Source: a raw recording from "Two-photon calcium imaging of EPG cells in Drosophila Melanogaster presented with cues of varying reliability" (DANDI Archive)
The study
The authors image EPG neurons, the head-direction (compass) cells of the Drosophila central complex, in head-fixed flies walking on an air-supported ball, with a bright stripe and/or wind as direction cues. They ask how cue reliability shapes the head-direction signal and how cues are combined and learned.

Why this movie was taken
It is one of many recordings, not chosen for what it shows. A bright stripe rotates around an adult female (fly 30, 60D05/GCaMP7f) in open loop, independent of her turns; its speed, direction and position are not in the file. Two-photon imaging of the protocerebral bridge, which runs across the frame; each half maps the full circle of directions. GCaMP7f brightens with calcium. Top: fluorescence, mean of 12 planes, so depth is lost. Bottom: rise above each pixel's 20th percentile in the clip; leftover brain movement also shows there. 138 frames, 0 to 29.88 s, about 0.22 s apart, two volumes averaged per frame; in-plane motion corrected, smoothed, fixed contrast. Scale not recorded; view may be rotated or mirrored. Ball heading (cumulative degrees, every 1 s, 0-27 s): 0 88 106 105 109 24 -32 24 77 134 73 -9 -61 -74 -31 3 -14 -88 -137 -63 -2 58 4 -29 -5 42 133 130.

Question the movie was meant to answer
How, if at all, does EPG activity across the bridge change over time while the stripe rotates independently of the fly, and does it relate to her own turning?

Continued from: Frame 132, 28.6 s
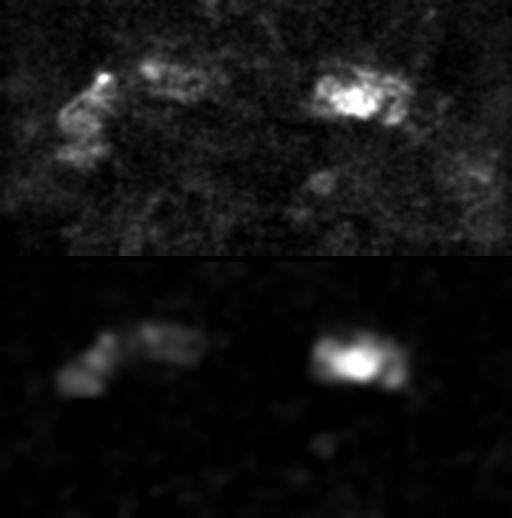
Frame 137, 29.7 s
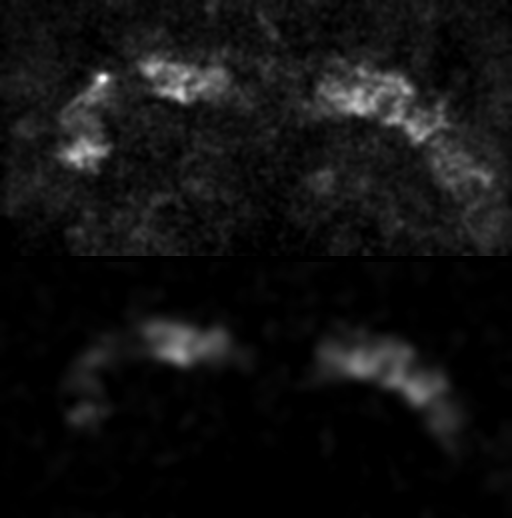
The compass estimate keeps travelling away from the wrap point, as a somewhat broad bump crossing dim glomeruli. In the second half, EPG calcium in the medial group fades steadily from 28.8 s as successively more lateral glomeruli light. In the first half, the lateral glomerulus drains while mid-half glomeruli strengthen and, by 29.7 s, recruit their medial neighbour. The matched shift and lost brightness difference repeat earlier passes. The first half's lateral end also brightens from 29.2 s, as it did at 24.0-24.2 s in the previous circuit; recurrence at the same stage points to weak activity or movement tied to the cycle, rather than a chance depth shift.

Her turning is unrecorded here, but this stage comes about 5.5 s after its counterpart near 24.2 s. Since about 9.8 s the bump has made almost three and a half circuits in one direction, while her net turn to 27 s was only about +55°. A rotating stripe dominating self-motion is the likeliest explanation. The first 10 s kept the same beat, with the medial group switching on near 3.8 and 9.7 s as it later did near 15.4, 21.2 and 26.7 s. What differed early was the route: the bump stepped back instead of going all the way round. Without the stripe's trajectory, cue following remains an inference.

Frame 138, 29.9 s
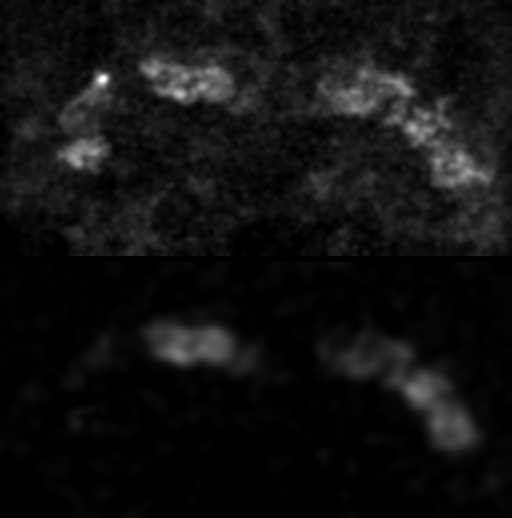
The compass estimate takes one more step toward the wrap point before the recording ends. In the second half, EPG calcium fades in the medial group and rises at the lateral end, while the glomerulus between stays bright. In the first half, the peak shifts to the more medial neighbour and faint activity appears further toward the midline. Both copies therefore advance together, still broad, as excitation moves forward and inhibition plus GCaMP7f decay clear the trail.

The pattern across the bridge last looked like this near 24.4 s, about 5.5 s earlier, so the rhythm persists to the end. A steadily rotating stripe dominating self-motion remains the likeliest account, but her turning here and the stripe's path are unknown.

The first half's lateral-end brightening fades within this frame, as it did between 24.2 and 24.4 s at the same stage, so it is a recurring event and not the bump's arrival.

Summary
EPG neurons encode heading as one bump of activity in the ellipsoid body ring, copied into each half of the bridge. In other work, recurrent excitation and broad inhibition shape the bump, PEN neurons shift it with turns (PMC5440168), and inhibitory visual ring neurons anchor it to cues (PMC12724720). Here both GCaMP7f copies move together throughout, as expected for one heading estimate. A beat of about 5.7 s runs through the whole clip: the second half's medial group switches on near 3.8, 9.7, 15.4, 21.2 and 26.7 s, and its lateral end near 1.5, 7.2, 13.2, 18.7 and 24.5 s. The route between these sites changes. In the first two cycles the bump creeps forward, jumps forward across the map's wrap point, then steps back (0.2-2 s, 6.3-7.4 s). Near 12-13 s it starts to step back, spreads over much of the circle, then sweeps forward instead. From then on it goes all the way round in one direction, at about 62°/s on average, with brief backsteps. It slows near the wrap point and medial group and runs faster between them.

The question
EPG activity clearly changes: the bump keeps one beat for 30 s, first going back and forth and then circling. Her turning alone does not explain this: ball heading changed by only about +55° from 10 to 27 s, and the bump advanced against positive turns at 13-14, 18-19 and 23-25 s. Turning is not independent of the beat, however. Her heading itself swings with a period near 6 s, and in the first 12 s bump steps matched her turns (correlation about 0.7, against 0.3 later), so early cue and self-motion effects cannot be separated. She was probably turning with the stripe. A stripe rotating at roughly 62°/s fits best. In another open-loop recording of this fly the bump circled the opposite way about every 2 s while her heading zigzagged at about 2 s; in another fly it circled every 3.9 s. A closed-loop stripe recording of this fly, with little turning, showed no such rhythm. The stripe's path is not in the file, so cue following remains inferred.

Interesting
1. The bump lingers near the wrap point, then jumps. The same fly also lingers near there when the bump circles the other way at three times the speed, which suggests an uneven compass map or a sticky state, though bright lateral-end glomeruli could bias the estimate. I am fairly sure of the pattern, not the cause. Logging stripe position and imaging the ellipsoid body would help.

2. Near 12-13 s the bump changes from stepping back to completing the circle, without a change of beat. Positive turns accompanied the early backward steps, but later positive turns did not stop the forward sweep. The visual map may have been updated, since plasticity in this network is promoted when flies turn (PMC9729112), or stripe input may have gained weight over self-motion. This is one switch in one trial. Repeated trials with recorded stripe position and finer turning data would test it.

3. The second half's copy is much brighter at the medial group (0, 11.6, 17.0, 22.9, 28.6 s), and the bump dims in mid-circuit. Both track position better than turn direction, and the dimmer glomeruli are mostly dim at rest too, so labelling or depth is the likely cause. A co-expressed calcium-independent marker, with planes analysed separately, could reveal any real asymmetry.

